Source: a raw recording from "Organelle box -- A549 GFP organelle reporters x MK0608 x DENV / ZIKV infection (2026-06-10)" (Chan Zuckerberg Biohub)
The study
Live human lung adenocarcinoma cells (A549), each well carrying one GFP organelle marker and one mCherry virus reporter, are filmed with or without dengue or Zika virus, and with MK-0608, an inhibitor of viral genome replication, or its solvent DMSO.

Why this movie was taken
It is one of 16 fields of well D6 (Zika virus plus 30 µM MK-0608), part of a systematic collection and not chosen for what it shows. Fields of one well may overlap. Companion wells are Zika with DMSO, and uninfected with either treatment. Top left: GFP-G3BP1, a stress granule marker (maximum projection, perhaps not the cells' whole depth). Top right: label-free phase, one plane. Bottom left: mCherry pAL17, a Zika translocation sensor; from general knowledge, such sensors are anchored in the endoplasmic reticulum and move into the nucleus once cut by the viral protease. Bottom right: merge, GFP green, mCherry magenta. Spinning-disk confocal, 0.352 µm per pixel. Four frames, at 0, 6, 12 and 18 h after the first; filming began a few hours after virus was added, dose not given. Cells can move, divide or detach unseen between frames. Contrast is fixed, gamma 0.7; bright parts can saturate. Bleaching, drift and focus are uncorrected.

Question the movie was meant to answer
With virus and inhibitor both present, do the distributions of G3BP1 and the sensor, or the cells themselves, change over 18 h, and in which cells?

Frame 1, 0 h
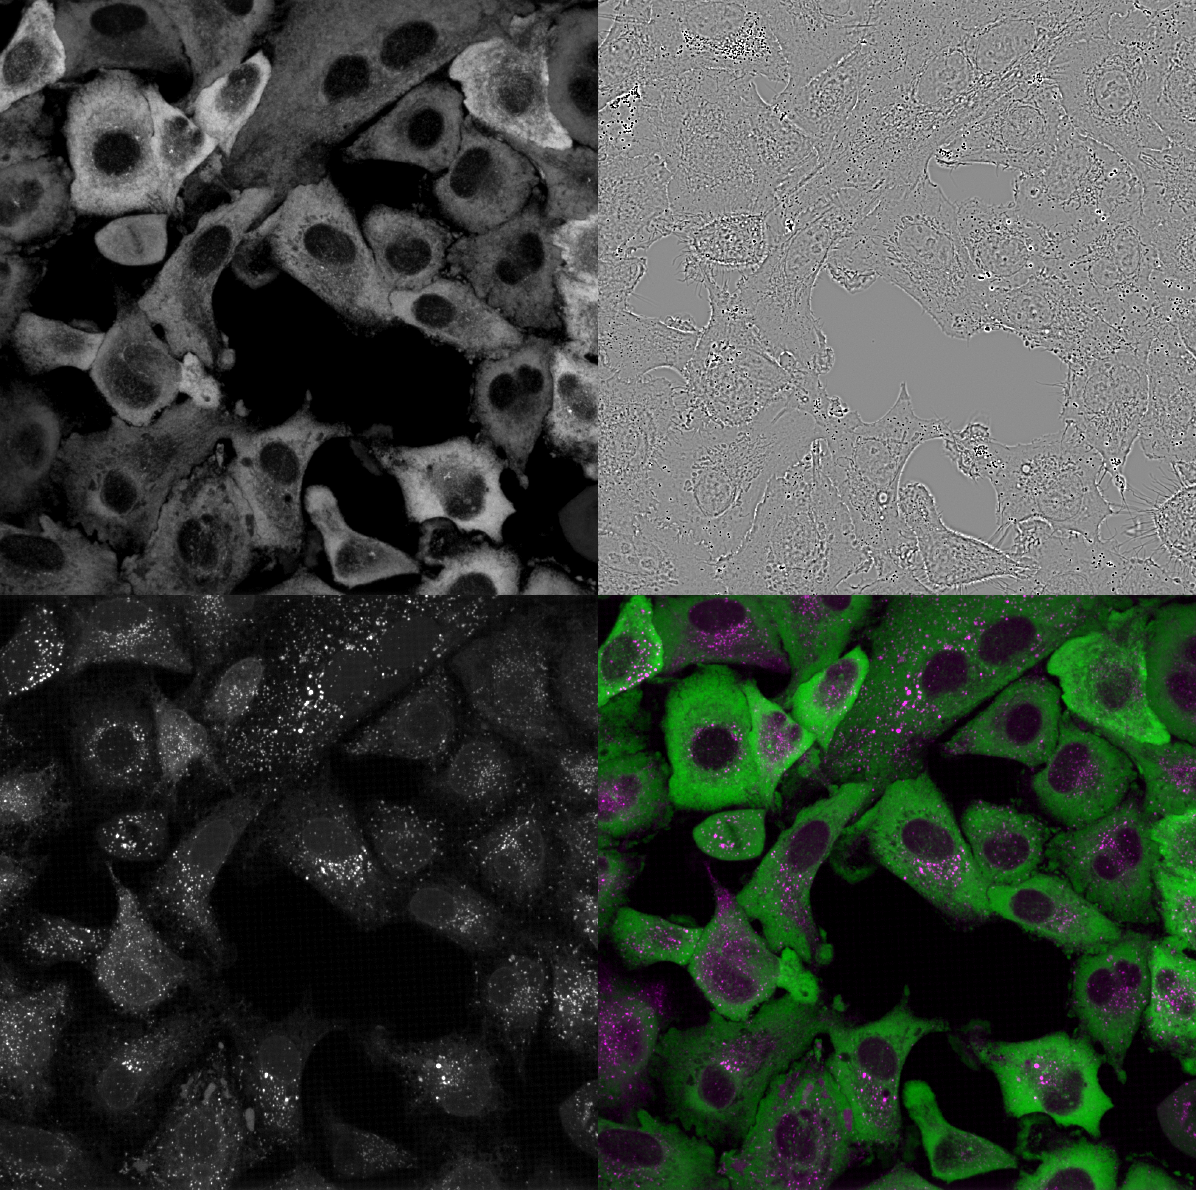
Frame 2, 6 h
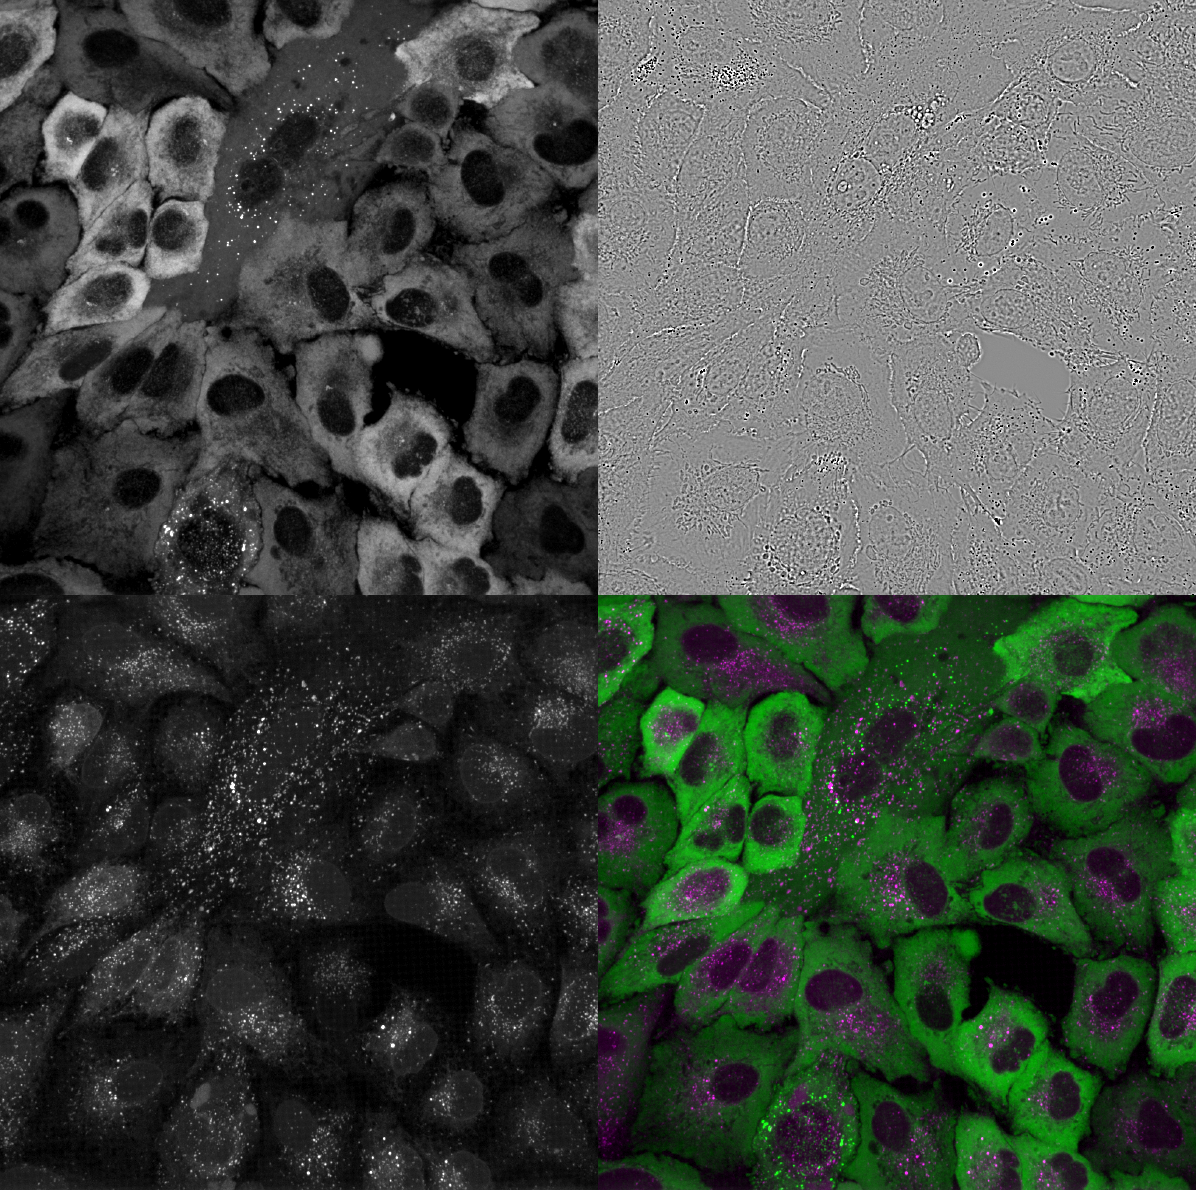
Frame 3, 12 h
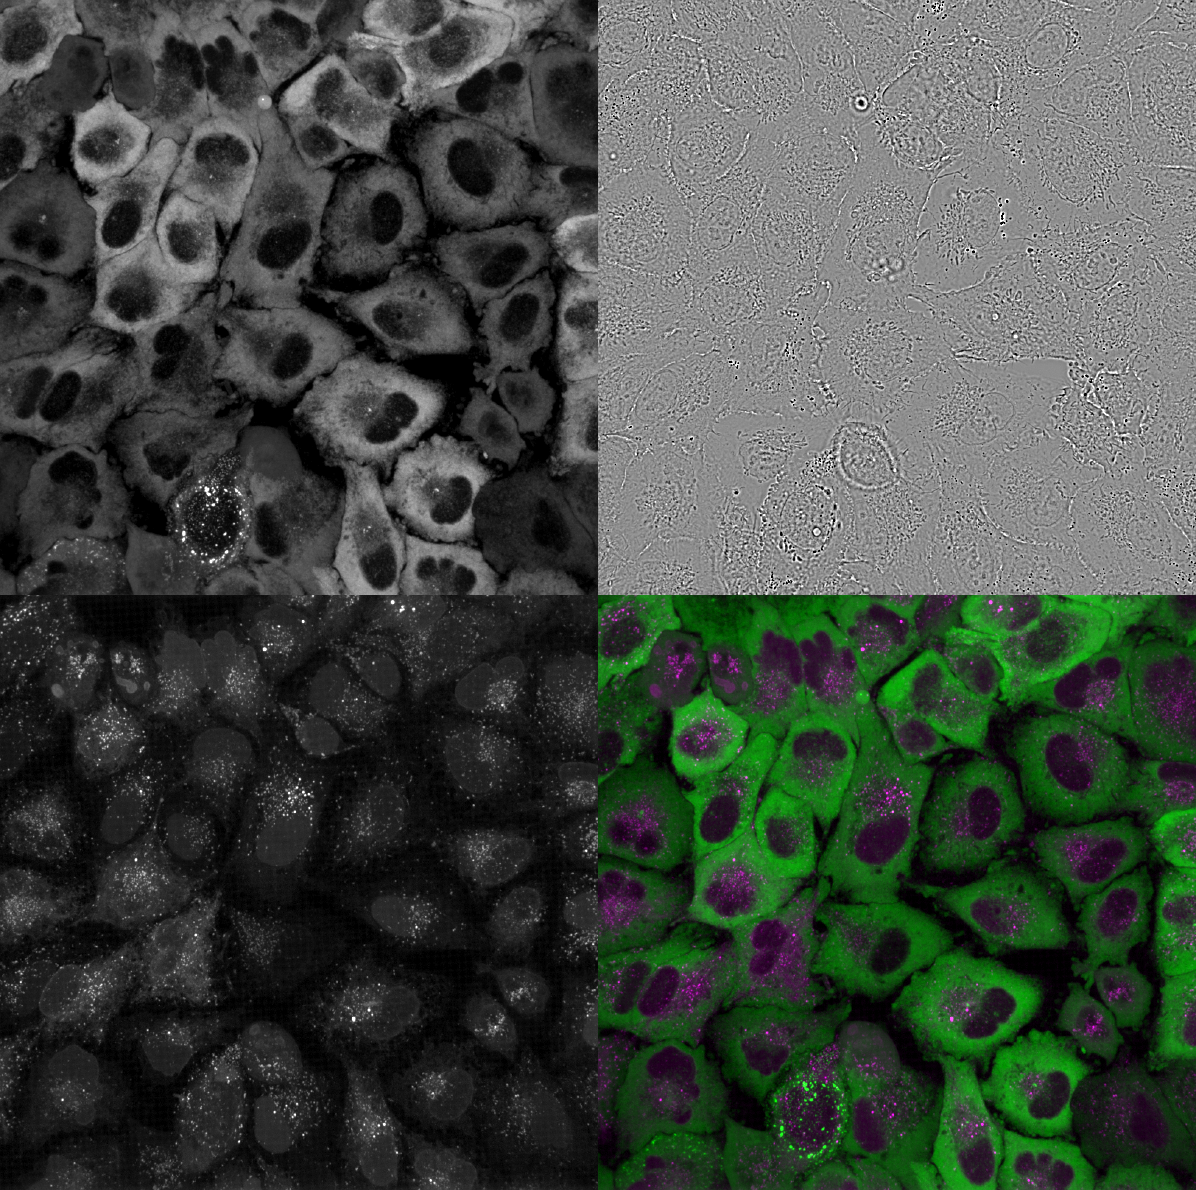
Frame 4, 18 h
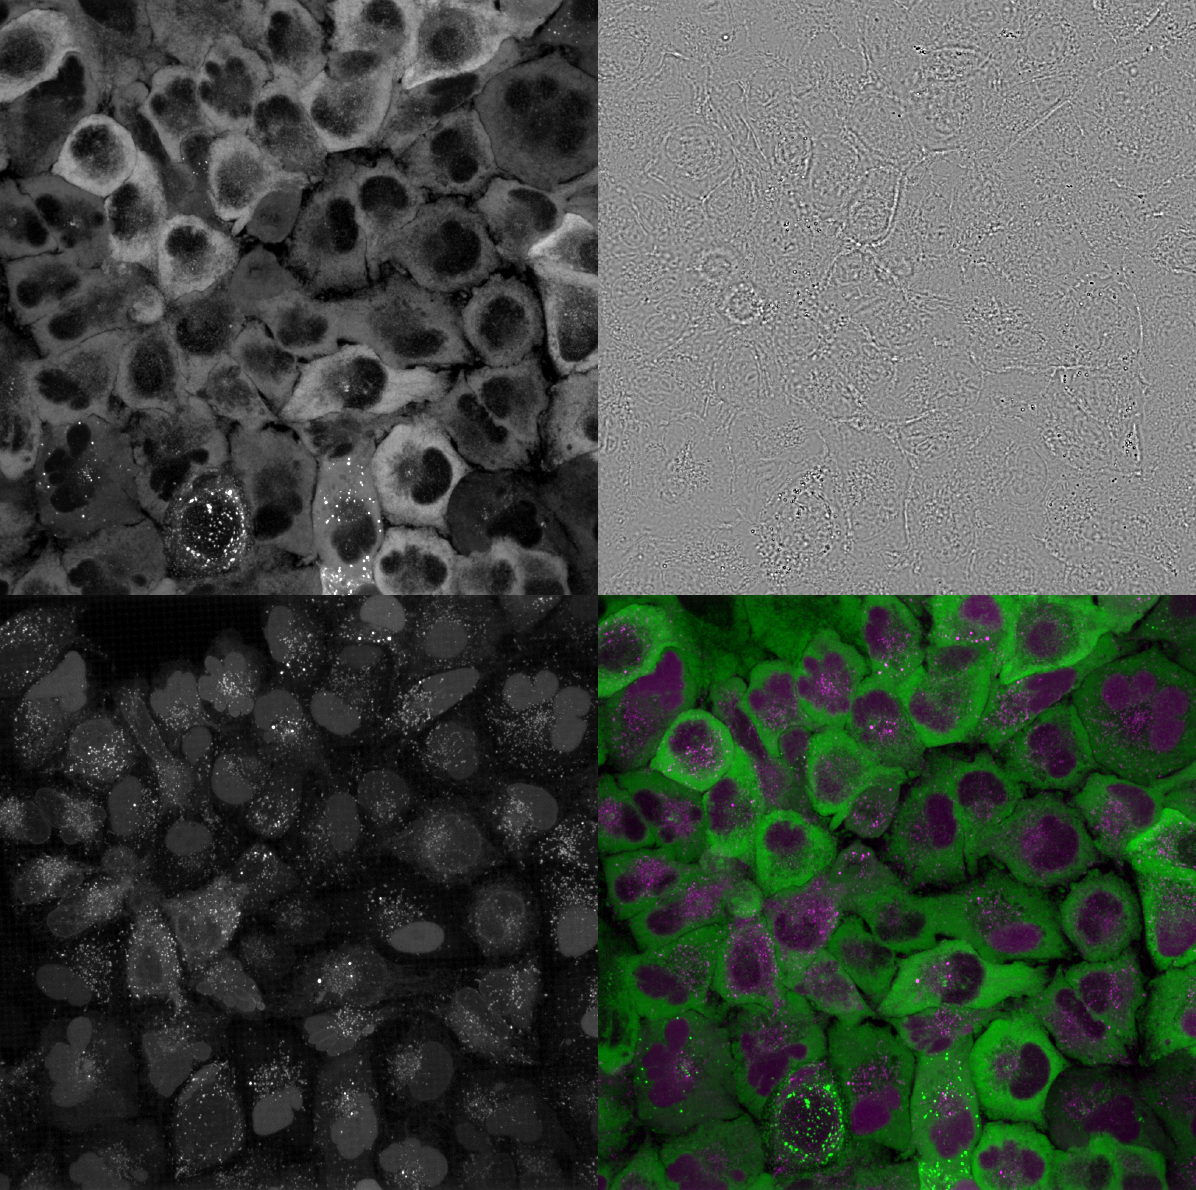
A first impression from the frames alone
One cell keeps G3BP1 foci at three time points, increasingly gathered around its nucleus, without a bright nuclear sensor disc. Seen: a cell in the same place carries abundant bright G3BP1 foci at 6, 12 and 18 h. They are scattered at 6 h, then form a tighter and partly coarser ring around the nucleus, while the nuclear sensor signal stays faint as neighbouring nuclei form discs. Known: stress granules usually dissolve when translation recovers, and growing granules can fuse and move inward along microtubules. Inference: the translation block may be lasting or recurring, and may hold back protease or sensor synthesis so that no cleavage is seen. A gelled, non-dynamic G3BP1 aggregate or foci captured by autophagy would look the same. If this is a PKR-type response that pre-empts viral translation, the cell would be a natural example of an infected cell that resists. Infection of this cell is not shown.

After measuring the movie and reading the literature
One cell with lasting foci, no nuclear disc
In one Zika-exposed, drug-treated culture a single large cell showed bright G3BP1 clumps in three frames, at 6, 12 and 18 h, lying nearer the nucleus after 6 h, and had no bright nuclear sensor at 18 h; whether it was infected, and why it differs from its neighbours, was not tested.

First, the limits. This is one cell. Infection, translation arrest and the nature of the foci cannot be tested in these data. The one available test of the proposed cause, whether foci go with less nuclear sensor, was neutral in 3 of 5 comparisons and opposite in 2 of 5.

The observation holds. A large cell at the bottom of the sheet has an even G3BP1 cytoplasm at 0 h and about 100-120 foci at 6, 12 and 18 h. The share of its GFP in foci is 1, 17, 26 and 28%. Between 6 and 12 h the foci move from 4.8 to 1.8 µm from the nuclear edge. About half of this is contraction of the cell; the rest is inward bias, measured with hand outlines on a maximum projection and with the cell cut by the image edge at 6 h. From 12 to 18 h there is no clear further step. Coarsening is weak.

At 18 h the cell lacks the nuclear disc of most neighbours: ratio 1.05 against 2.41, 23rd percentile of 57 nuclei. It is not a low expresser. Against a clean 'no cleavage' reading, at 6 h its nuclear value was at the 89th percentile and its ratio 1.63.

Controls: clear foci occur in 3 of 4 virus movies, and in 0 of 444 uninfected nucleus observations at 6-18 h. That fits virus-associated condensates, by inference, with one well per condition. Foci-bearing cells usually show nuclear sensor: 45 of 50 observations in the frames tested had a ratio of 1.6 or more, and 2 of the 5 exceptions are this cell. A few earlier comparisons at 6 h went the other way, partly from false flags. One C6 cell kept foci at 12 and 18 h with a disc. No three-frame case without a disc was found in 3 other virus movies.

The cell was already odd at 0 h: granular in phase, with smooth sensor-bright bodies. A sick cell in non-specific stress and an infected cell arrested early would look alike. Three frames cannot separate one episode from several, nor can G3BP1 alone separate stress granules from RNase L bodies or a gelled aggregate.

The nearest opened paper, PMC10830107, reports stress granules in 10% of ZIKV-infected A549 cells; RNase L bodies and hours-long granules in live infected cells are also known. No paper accompanies the record. What is left is one measured outlier of unknown infection state. It would take minute-scale imaging, cycloheximide or FRAP, and dsRNA, NS3 and eIF3 staining of the same cell to go further.

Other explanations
1) Stress or degeneration unrelated to viral replication in an abnormal, shrinking cell (about 30%). For: granularity and inclusions at 0 h; area falls about 27-31% or more. Against: no foci-rich cell in the 2 uninfected movies. May overlap with the leading reading.
2) Gelled G3BP1 aggregate, autophagic capture or lysosomal granules (about 15%). For: three-frame presence, gathering, granular phase. Against: foci do not match sensor puncta. Untested.
3) RNase L-dependent bodies: a subtype of the leading reading, not separable by G3BP1 alone. Published RLBs are small and spherical and predominate in wild-type A549 after dsRNA; the larger clumps here (merged blobs up to 17 µm2) lean to stress granules, weakly.
4) Ring solely from projection or contraction (about 5%). About half of the inward step is contraction; the rest rests on hand outlines.
5) Low sensor expression: disfavoured (37th-78th percentile).

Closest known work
NEAREST OPENED: PMC10830107 (passages): A549; 10% of ZIKV-infected cells had stress granules at 24 h, nearly all SG-positive infected cells p-eIF2α positive; dsRNA gives RLBs in wild-type cells. Same: cell line, virus, G3BP1 foci in a minority. Left as new: only one followed cell with foci at 6, 12 and 18 h and no nuclear sensor disc, under MK-0608.
PMC7008361 (opened, passages): live A549 after poly(I:C); RLBs distinct from SGs; SG assembly, disassembly and reassembly scored. No virus sensor or perinuclear gathering in passages read.
PMC13497286 (opened, passages): G3BP1-GFP live imaging for about 22 h; coronavirus granules persist through exponential growth, longer with an nsp15 mutant. Other viruses and cells.
PMC6613768 (opened, passages): ZIKV and stress granule proteins in Huh7, fixed.
PMC3216988 (abstract only): drug-induced granules coalesce near the nucleus, microtubule-dependent.
PMC6069192 (abstract only): stable G3BP1-containing nsP3 granules, chikungunya replicon.
PMC10653888 (abstract only): PKR response enhances DENV and ZIKV replication, no translation arrest with ZIKV; counts against simple PKR resistance.
PMC5850402 (abstract only): live ZIKV reporter.

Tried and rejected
Autofluorescence or bleed-through: little overlap, by eye only. Saturation: about 1% or less of cell pixels. Repeated or spliced frames: foci and neighbours differ each frame. Low sensor expression: rejected. Foci generally blocking sensor: not supported (2 of 5 opposite, 3 of 5 neutral). Detector limits: a threshold of 6 bright specks also flags cells at 0 h (3 of 125 in uninfected movies) and in D6_0, where no foci-rich cell is visible; the flagged neighbour at (276,502), 18 h, and probably two at 12 h, are contaminated by the target's foci. No second field of C6 or of either uninfected well was opened (limit of 5). Bleaching is uncorrected; sensor comparisons are therefore within frame.

